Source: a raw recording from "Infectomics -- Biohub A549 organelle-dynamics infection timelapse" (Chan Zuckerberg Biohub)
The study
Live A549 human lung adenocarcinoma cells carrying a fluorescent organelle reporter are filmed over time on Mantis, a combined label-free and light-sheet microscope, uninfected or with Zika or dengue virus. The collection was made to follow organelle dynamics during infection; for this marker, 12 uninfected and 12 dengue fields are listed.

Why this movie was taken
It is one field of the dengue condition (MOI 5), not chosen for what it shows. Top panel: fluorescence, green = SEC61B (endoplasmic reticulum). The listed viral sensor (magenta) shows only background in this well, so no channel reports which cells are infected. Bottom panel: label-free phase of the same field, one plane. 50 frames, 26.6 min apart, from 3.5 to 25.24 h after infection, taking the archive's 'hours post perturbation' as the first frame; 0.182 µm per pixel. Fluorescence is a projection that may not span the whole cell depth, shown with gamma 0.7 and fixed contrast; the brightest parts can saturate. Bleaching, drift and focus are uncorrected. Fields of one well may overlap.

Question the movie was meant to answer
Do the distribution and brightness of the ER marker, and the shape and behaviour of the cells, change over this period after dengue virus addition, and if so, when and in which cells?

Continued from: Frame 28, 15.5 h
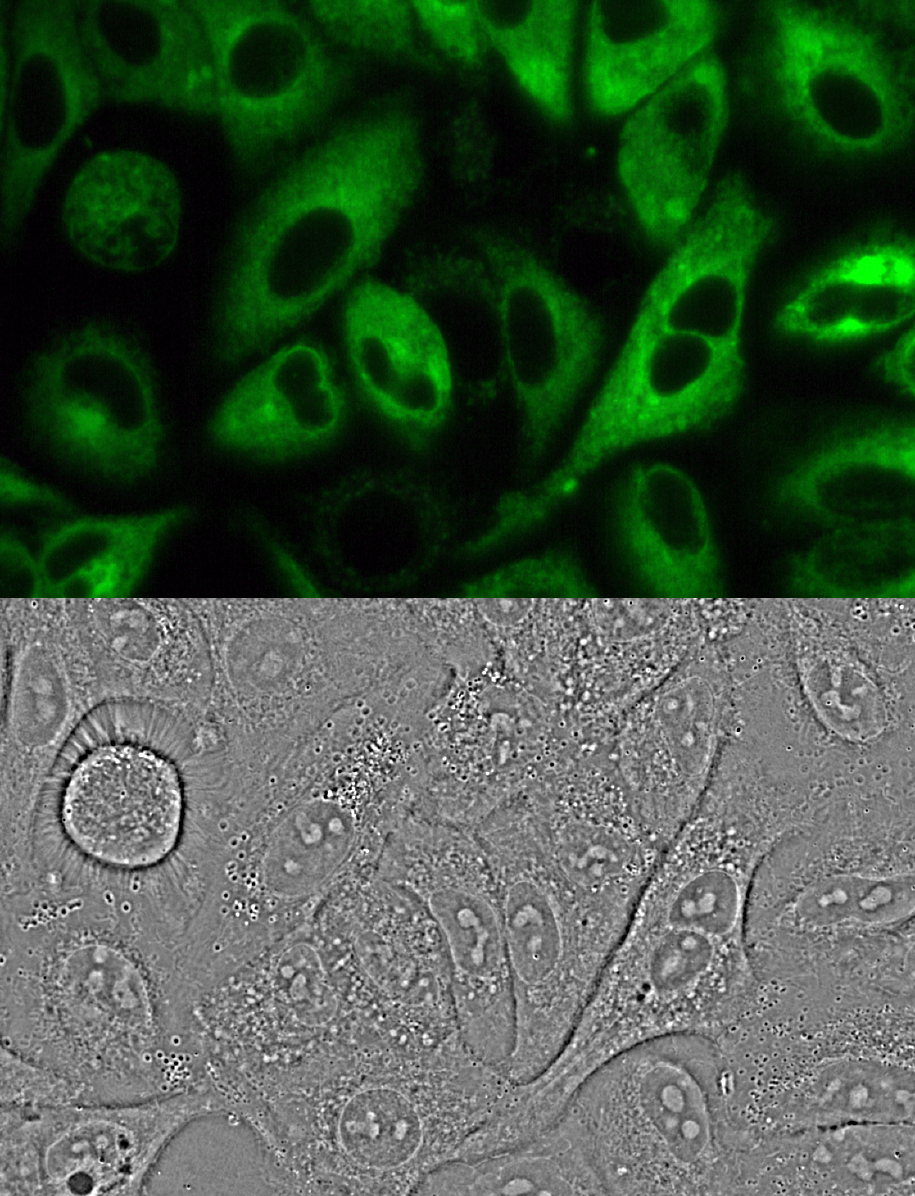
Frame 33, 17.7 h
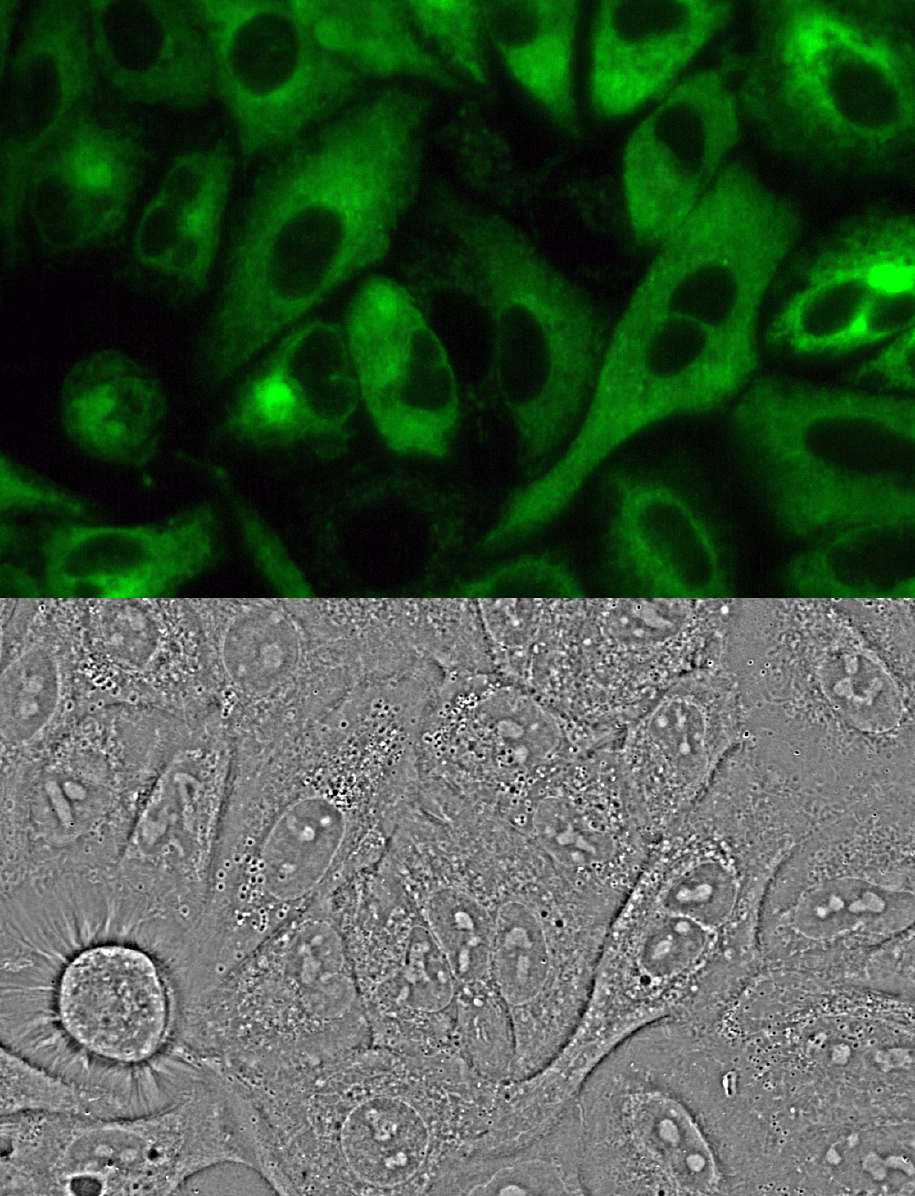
ER is concentrating beside the nucleus in several cells at once, most clearly in newly divided ones. The broad cell's rounding was mitotic: two daughters are separating at 15.9 h and have flattened by 16.4 h, with SEC61B rims around their nuclei. Both then draw ER into a compact focus in a nuclear indentation, diffuse at 16.4 h and distinct by 16.8–17.2 h, while one nucleus stays deeply lobed. A daughter of the triangular cell rebuilds a focus beside its lobed nucleus: faint until 16.8 h, it brightens sharply through 17.7 h, spreading from about 20 to 70 µm²; its sister has no comparable focus.

These foci follow division, so pre-mitotic gathering is an unlikely cause. Dengue-induced membrane clustering is a candidate: flaviviruses gather host ER into perinuclear replication compartments, rising from about 16 h for Zika and seen with dengue too (PMC10754076). ER crowding at the centrosome or local thickening would look similar.

ER also thickens beside the nucleus in the large cell at the far upper edge from about 16 h. The large cell bordering the open substrate instead evens out its juxtanuclear ER by 17.3 h, then becomes a sphere held by retraction fibres at 17.7 h, probably entering mitosis. In the very bright cell, ER intrudes between two nuclear lobes, although phase suggests one folded nucleus. Many other cells keep an even ER, so any response is cell-specific.

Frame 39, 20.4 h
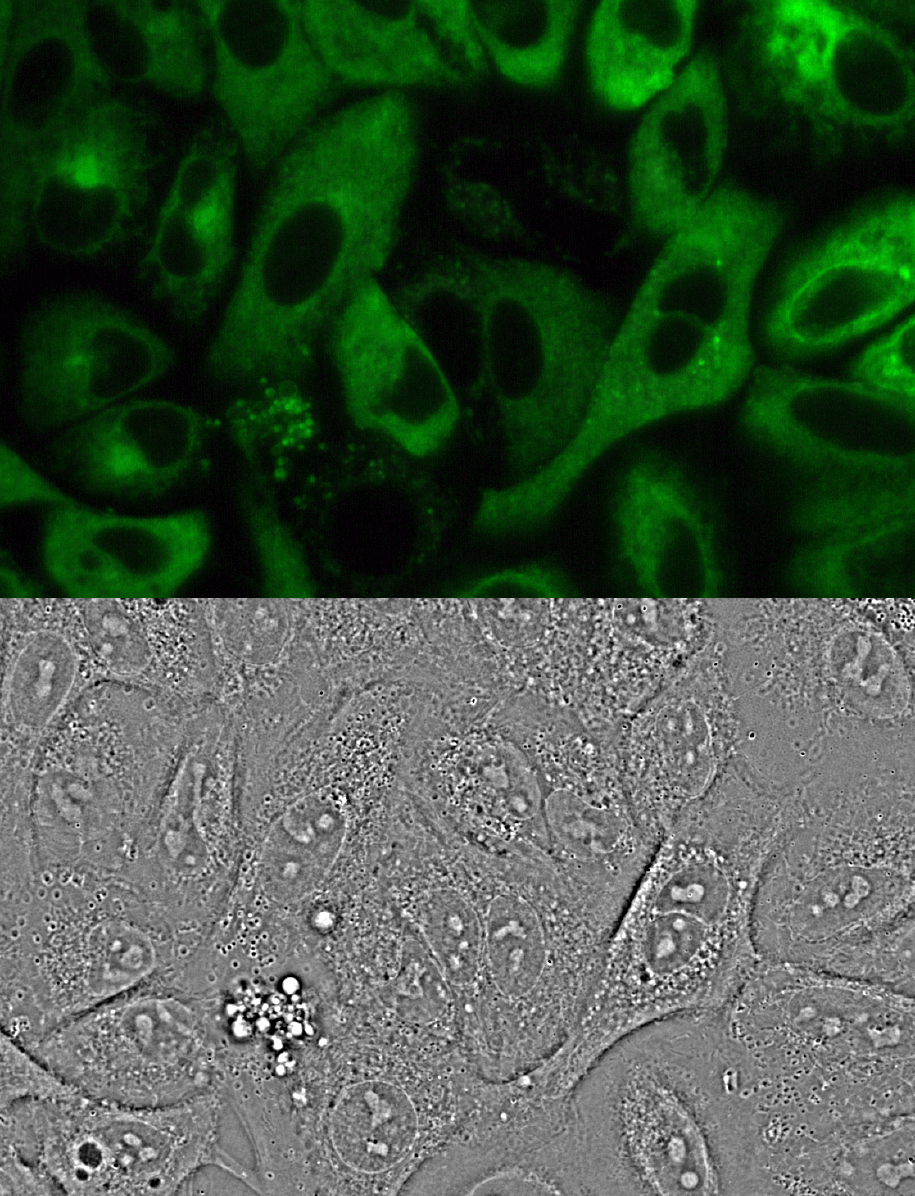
The daughter of the triangular cell that built the compact ER focus dies, most likely by apoptosis. Its focus disperses by 18.1–18.6 h while its nucleus shrinks and beads line its border. By 19.0 h the cell has contracted into a cluster of SEC61B-bearing blebs, and by 19.5 h it has broken into separate, refractile bodies that remain at 20.4 h. In other apoptotic cells, caspase-activated actomyosin contraction drives such blebbing. The focus came before death, but that order alone cannot separate viral membrane clustering from ER stress or damage from the recent division; infection and ER stress can also act together. The neighbours stay intact, and the two far-left sisters keep their foci.

The rounded cell next to the open substrate was indeed dividing: it is cleaving at 18.1 h, and both daughters have re-formed SEC61B-lined nuclei by 18.6 h, then spread. The lower one has dense ER beside its nucleus by 19.9 h.

In the very bright cell, the dense mass is lost from view between 19.5 and 19.9 h, leaving ER around one smooth oval nucleus. Dispersal or turning is likely, but the mass lay where the cell leaves the field, so it may have moved out of sight. The binucleate cell regains bright puncta from 19.0 h.

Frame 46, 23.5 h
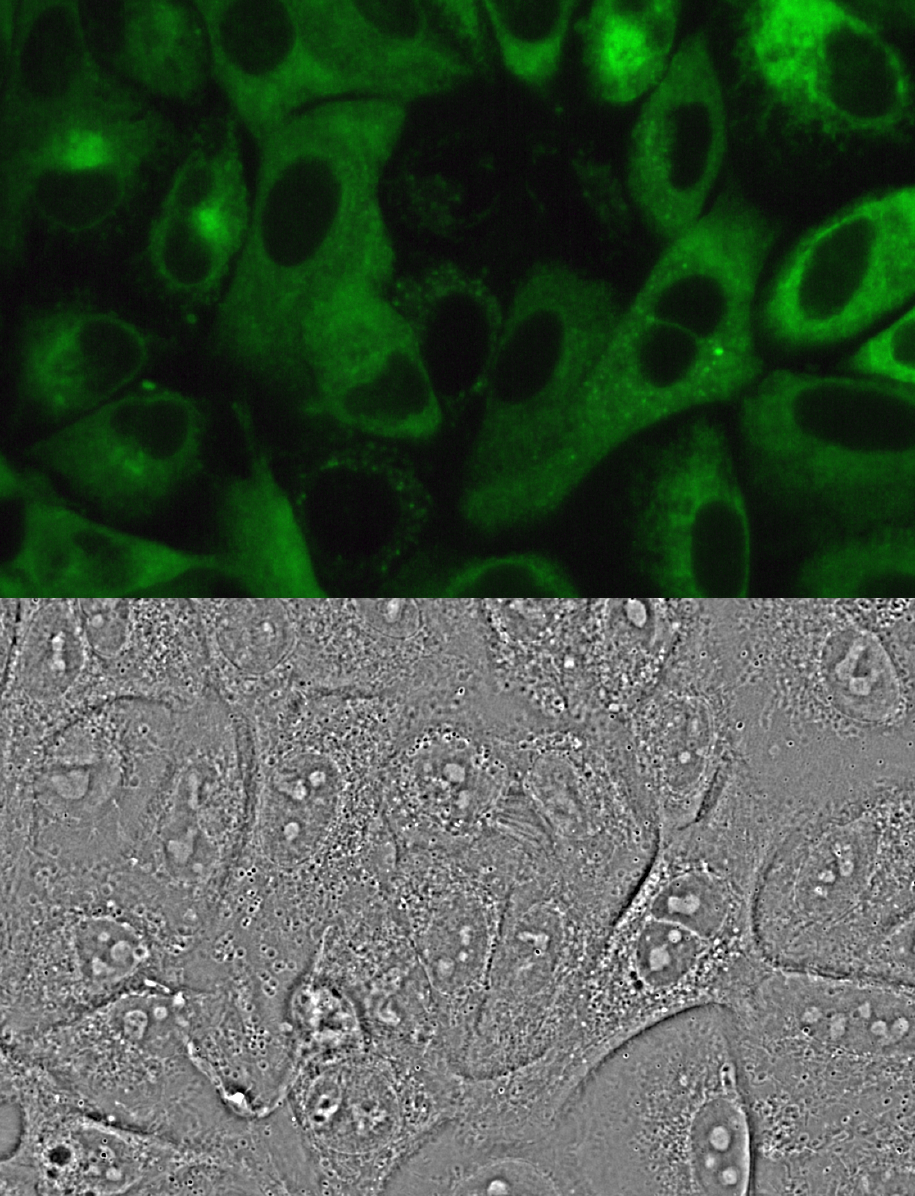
The apoptotic cell's remains are being dispersed and cleared. Its SEC61B-bearing bodies spread between neighbours at 20.8–21.2 h, then most of their signal disappears by 22.1 h, leaving a crumpled strand and a compact granular mass in phase. Late membrane rupture and protein breakdown probably remove the reporter. From 22.1 h, ring-shaped inclusions without detectable SEC61B appear within the nuclear outline of the low-reporter cell below, while small bodies line that cell's margin from 20.8 h. It may have engulfed fragments that now press on or overlie its nucleus, although debris resting on the cell or new vacuoles could look similar. Adjacent cells spread into the vacated area, including an ER-filled process that broadens by 23.5 h.

Juxtanuclear ER foci persist in the two far-left sisters with no sign of death, so such gathering does not by itself predict rapid apoptosis. Another cell joins them: the slower daughter of the first division, at the upper edge, condenses its ER from about 22.6 h into a dense mass beside its nucleus and draws in its outline. In a cell closer to the dead one, similar ER thickening fades by 23.5 h. The very bright cell beside the binucleate one keeps a smooth nucleus. ER changes remain cell-specific and sometimes reversible, and dengue's contribution is unresolved.

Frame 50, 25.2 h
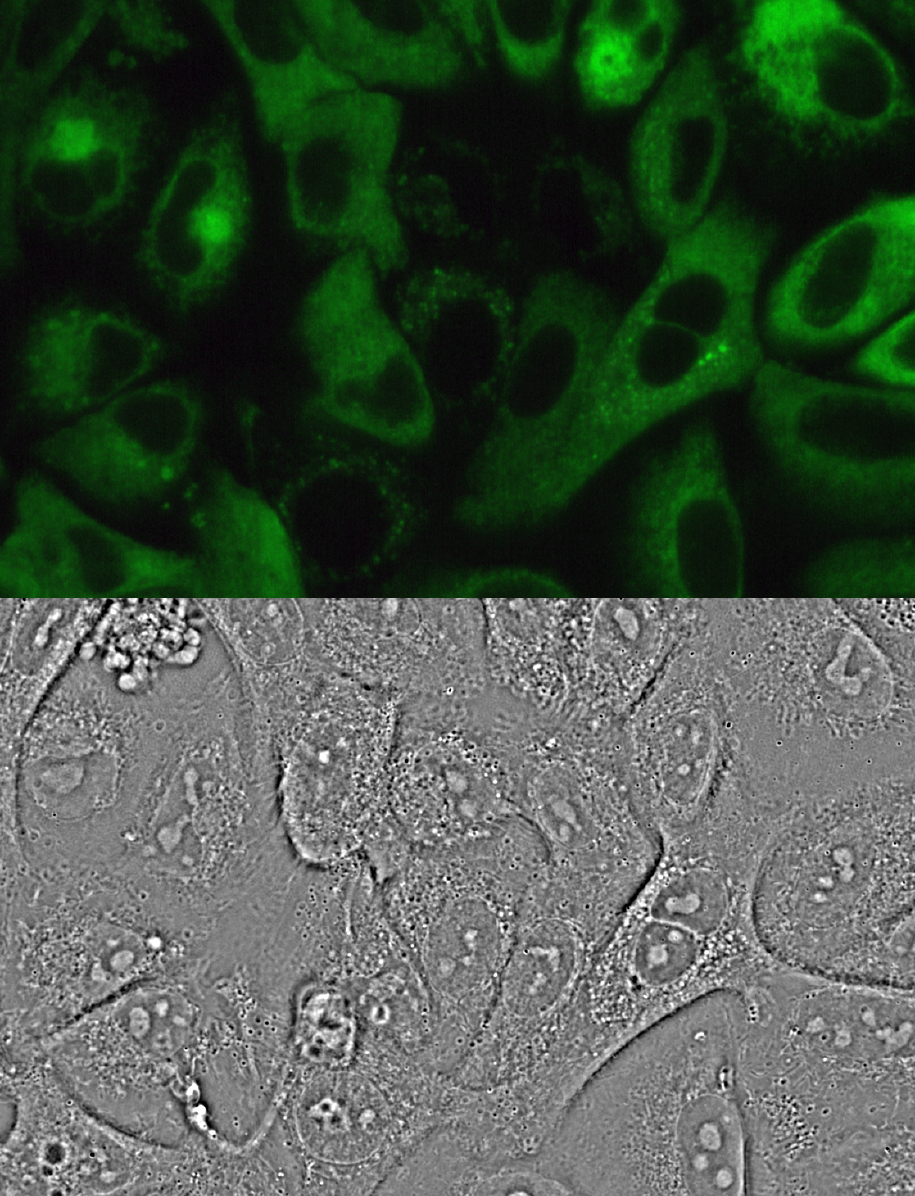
A second cell dies, and a neighbour contracts abruptly. At the upper left edge, a cell with diffuse, dim SEC61B becomes a cluster of refractile, bleb-like bodies between 24.8 and 25.2 h, leaving only faint ER fragments, most likely by apoptosis. It had no bright juxtanuclear focus at 23.5–24.8 h, though by 24.8 h its ER shows vacuole-like holes. The two far-left sisters with foci survive. Their foci persist in nuclear indentations, covering roughly 45–55 µm², and could be crowded centrosomal ER or viral membrane clusters. The slower daughter of the first division also keeps its dense ER mass and stays contracted at the upper edge.

The large neighbouring cell with a smooth oval nucleus is spread until 24.8 h, then by 25.2 h pulls in, exposing bare space around it. Its nucleus shrinks and its ER still outlines it. Pre-mitotic rounding or early death are both possible, and the movie ends before deciding.

The binucleate cell gains a few puncta beside its lower nucleus. By 25 h, ER concentration is confined to some cells, and nothing in this field reports which of them are infected.

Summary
The ER in these A549 cells is a continuous network that follows cell shape and is rebuilt at each division. SEC61B, a translocon subunit, reports it together with the nuclear envelope. At 3.5 h most cells hold an even ER around smooth nuclei. Six divisions are followed (about 3.9, 9.3, 13.3, 14.6, 15.9 and 18.1 h), and a seventh probably occurs at 11.9 h at the field edge. Cells round up and, where the reporter is bright enough, ER surrounds the cleared chromosome region, then re-encloses the daughter nuclei, some of which stay lobed for hours. Between divisions, cells migrate and their ER stretches with them.

Dense juxtanuclear ER builds from about 10–12 h in two cells that later divide, and from 15–17 h in at least four more. One recently born daughter with such a focus loses it and dies at 18.6–19.5 h, probably by apoptosis. The far-left sisters keep their foci to the end, and a daughter of the first division forms a late one from about 22.6 h. A cell without a bright focus dies at about 25 h. The very bright cell's ER mass changes form and is lost from view at 19.9 h, whereas the binucleate cell stays intact and undivided.

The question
Yes, in some cells. Compact ER foci averaged none per frame before 8 h, about 0.3 at 8–12 h, 2.6 at 12–16 h and 4 at 17–21 h, then stayed near 3.5. A second dengue field of this well showed the same rise; a dengue field in another well showed a weaker, later one. Three uninfected fields stayed below 0.5 throughout, despite many divisions. Blebbing deaths with lasting debris recurred in all three dengue fields examined but were not seen to arise in sampled frames of the uninfected ones. The timing and place fit flavivirus replication compartments, which concentrate host ER near the nucleus (PMC10754076). Typical ER signal fell to about 43% of its start here, against 57–63% in uninfected fields, so bleaching probably explains much but perhaps not all of the dimming. The foci and deaths are thus linked to the dengue condition, but the uninfected fields all come from one well, most foci here are in one dengue well, and no channel shows which cells are infected. No single change can be assigned to dengue.

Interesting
1. The two persistent far-left foci belong to sisters of the broad cell that divided at 15.9 h, and the dying daughter's focus also followed division. Delayed ER respreading after mitosis is a weaker explanation, because daughters of five uninfected divisions showed no such focus. Mitosis might let scattered viral ER clusters merge as the network reassembles, or infection shared by sisters might surface at the same time. The lineage is fairly sure, the cause is not. Track sisters in more wells, then stain for dengue NS3, double-stranded RNA and centrosomes.

2. The binucleate cell keeps two apposed nuclei for almost 22 h without dividing. It could be arrested after failed cytokinesis or fusion, or simply cycling slowly. The observation is firm, arrest uncertain. Film longer with a FUCCI reporter and stain for p21.

3. One daughter of the triangular cell dies while its sister survives, and a low-reporter neighbour may engulf the remains, since inclusions appear over its nucleus from 22.1 h. Unequal stress or viral load could explain the different fates. Death is likely apoptotic, engulfment tentative. Use a caspase-3 reporter, viral staining, and three-dimensional imaging with a pH-sensitive debris label.

